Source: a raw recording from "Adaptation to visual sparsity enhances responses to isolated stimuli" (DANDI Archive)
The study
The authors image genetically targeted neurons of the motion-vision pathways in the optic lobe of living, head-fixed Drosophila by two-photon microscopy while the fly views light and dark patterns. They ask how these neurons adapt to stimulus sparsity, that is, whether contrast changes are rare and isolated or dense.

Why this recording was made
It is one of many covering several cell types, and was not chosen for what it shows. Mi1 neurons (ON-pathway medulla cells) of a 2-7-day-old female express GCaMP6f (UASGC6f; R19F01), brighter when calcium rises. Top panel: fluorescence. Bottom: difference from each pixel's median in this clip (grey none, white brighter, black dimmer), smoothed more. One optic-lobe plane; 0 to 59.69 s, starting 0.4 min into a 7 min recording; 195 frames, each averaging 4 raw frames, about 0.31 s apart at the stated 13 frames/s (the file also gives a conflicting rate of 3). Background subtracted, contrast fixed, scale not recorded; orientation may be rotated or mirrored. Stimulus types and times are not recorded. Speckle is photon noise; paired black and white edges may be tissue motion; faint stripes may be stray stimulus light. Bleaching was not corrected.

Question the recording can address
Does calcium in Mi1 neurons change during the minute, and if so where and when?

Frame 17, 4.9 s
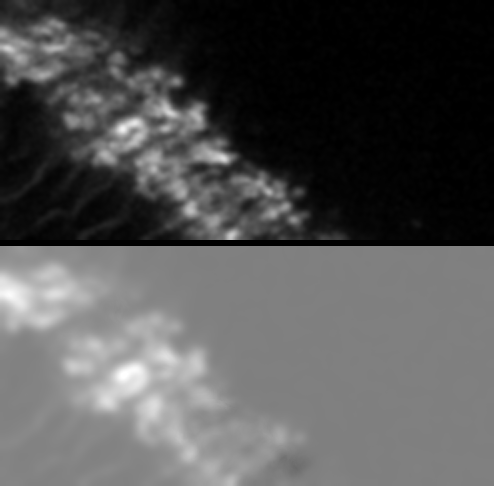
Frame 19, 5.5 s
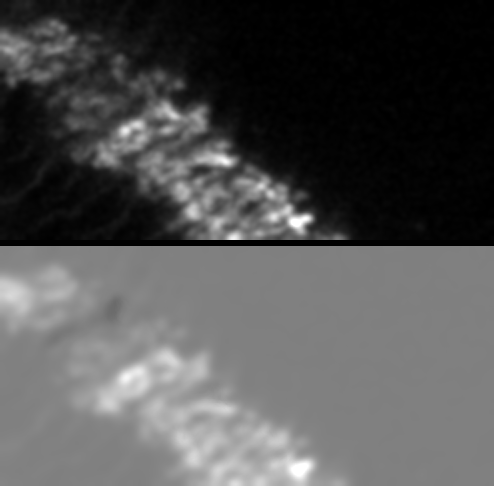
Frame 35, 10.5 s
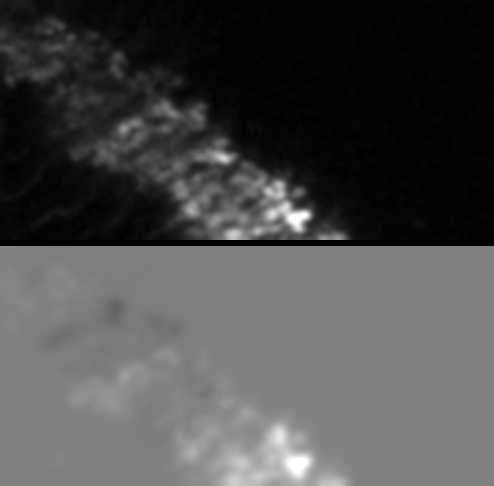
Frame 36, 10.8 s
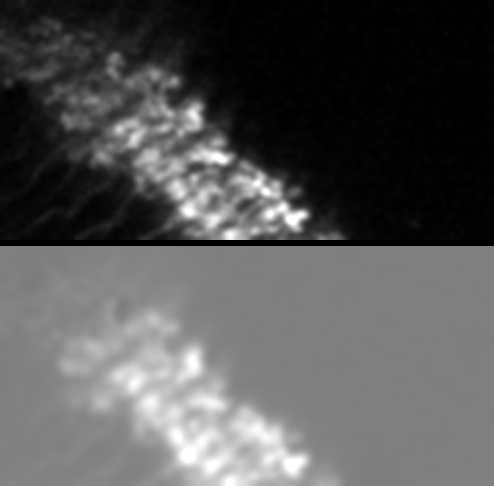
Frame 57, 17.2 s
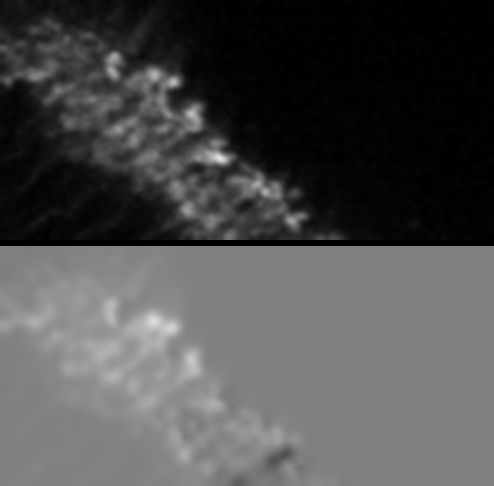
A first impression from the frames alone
Alternating Mi1 calcium waves whose form repeats every fourth wave. Seen: brief waves about 6 s apart cross the row in about 0.5-0.7 s in strictly alternating directions, with onset and decay in the same order. The notes measured waves four apart as much more alike (mean correlation 0.87) than neighbours or alternate waves (about 0.5-0.6). The tip half gains little in the tip-led waves at 23.9 and 48.3 s but much at 10.8 and 36.0 s. The far end is weak in the far-led waves at 17.6 and 42.6 s. Inference: two physically different stimuli probably give each apparent direction, such as edges in four directions projected onto one row of columns. Amplitude along the row would then carry information that direction along the row does not. The unlisted stimulus is the ordinary explanation, so the interest lies in how much a single plane reveals about it.

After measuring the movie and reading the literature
Repeating set of four visual sweeps in Mi1
In one fly, nine of nine brief calcium waves swept along a row of visual neurons in alternating directions and all nine best matched a wave four or eight places away, most probably because the fly was being shown a repeating set of four moving stimuli, although the stimulus record is missing.

The decisive tests, a stimulus log, receptive-field maps and the rest of the 7 min recording, cannot be run here, so the cause is inferred from one fly and nine waves. In a second fly only one of two predicted waves had the predicted direction.

Mi1 cells sit one per column in the medulla and signal brightening, so a light edge crossing the visual field should light up neighbouring columns in turn. That is what is seen. Nine brief calcium rises, 5.5-6.8 s apart, cross the row in strictly alternating directions, 9 of 9.

The stronger claim also holds. All nine waves find their best match four or eight places away. Mean space-time correlation is 0.81 at four waves and 0.82 at eight, against 0.38 for neighbours and 0.58 for alternate waves. With direction held fixed, same-class waves still agree better: 0.80 against 0.53 for far-led, 0.84 against 0.61 for tip-led. This is the best of 30 possible splits, about 0.03, and the runner-up is not far behind. Averaging four raw frames does not produce it: a two-form simulation at the real frame times never reached the observed gap, though its noise was too mild. Tissue shifts are about one raw pixel, somewhat larger in waves 3 and 7. The stress on amplitude is overstated; amplitude alone sorts waves weakly, and timing and duration sort them better.

Transit slopes fall roughly into two opposite pairs, as two perpendicular pairs of edge directions projected onto one line of columns would give. Two directions at two speeds, or light and dark bars, are not excluded. An origin outside the fly is better supported than which stimulus it was. Carrying the 24.8 s cycle to a different fly predicts waves at 4.85 and 10.61 s of rec_16123743; waves occur there somewhat early, the second in the predicted direction, the first with no clear order, and the train then ends near 100 s. Since I noticed the timing first, this is a hint rather than a confirmation.

The nearest opened paper, PMC13211874, always began its T4/T5 recordings with ON and OFF edges in four directions to choose regions of interest. The source paper could not be opened.

Conclusion: the pattern is real in this movie and probably ordinary, a retinotopic response to a repeating screening stimulus. It helps reconstruct a missing stimulus timetable and adds little about Mi1. Direction- or history-dependent gain remains possible, with two of the four classes consistent and one against.

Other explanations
1) Two directions at two speeds, widths or polarities (light and dark bars): about 25-30%. For: within each direction the classes differ in transit time and duration; the dataset abstract says early neurons respond positively to sparse stimuli of both polarities. Against: nothing decisive without the log.

2) Only two stimuli, with the four-wave similarity from chance, drift or local column states: about 5-7%. For: 2-3 waves per class; within-direction test only 1 of 30, runner-up close; sustained bright columns add to amplitude. Against: 9 of 9 best matches in class, lag 8 as high as lag 4, two-form simulation never reaches the observed gap, control windows 0.16.

3) Full-field flashes: under 2%. Against: opposite ordered onsets in 9 of 9 waves.

4) Spontaneous travelling waves: about 3%. For: Mi1 columns show sustained local elevations between waves here and in rec_16123743, and timing is not perfectly regular. Against: exact alternation, a four-item cycle, roughly predicted times in another fly.

5) Tissue motion, stray light, saturation or frame averaging: under 2%. For: estimated shift is larger in waves 3 and 7. Against: shifts of about 1 raw px against bins of about 10, whole-column rises, few pixels at maximum, sampling simulation negative.

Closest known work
Nearest, PMC13211874 (passages opened). Same: GCaMP6f two-photon imaging of Mi1, and T4/T5 sessions that always start with ON and OFF edges in four directions (20 deg/s) for ROI selection. Differs: in the passages read the four-direction edges were for T4/T5; Mi1 was tested with full-field flashes and for temporal and spatial filters; no kymograph along a row of Mi1 columns was seen. What is left as new is only that one unlogged Mi1 minute can be sorted into four sweep forms, a matter of reconstructing the stimulus.

PMC6823504 (passages opened): Mi1 at about 13 Hz with voltage and glutamate indicators, stochastic stimuli.

PMC8371135 (passages opened): receptive fields mapped with horizontal and vertical ON and OFF bars in Tm9 and related cells.

PMC10103069 (passages opened): retinal movements shift receptive fields; a possible, untested cause of the timing jitter.

PMC5582866 and PMC8658541: listing only, not opened.

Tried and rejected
Amplitude profile alone as class marker: weak (rank 324 of 7560). Inter-wave windows as negative control: 0.16 at lag 4, though lag 7 (one pair) gave 0.34. Reset of sustained column states by waves: profile correlation 0.29 across, 0.26 within, no support. Frame-sampling origin of the four forms: simulated and rejected. Tissue motion: measured, about 1 raw px. Predicted C wave in rec_16123743: direction not confirmed. L1 and L3: no comparable train. T4/T5 movie not opened (8.1 min in). Ten searches found no paper plotting this. Not runnable: stimulus log, receptive-field maps, the remaining minutes of the recording.

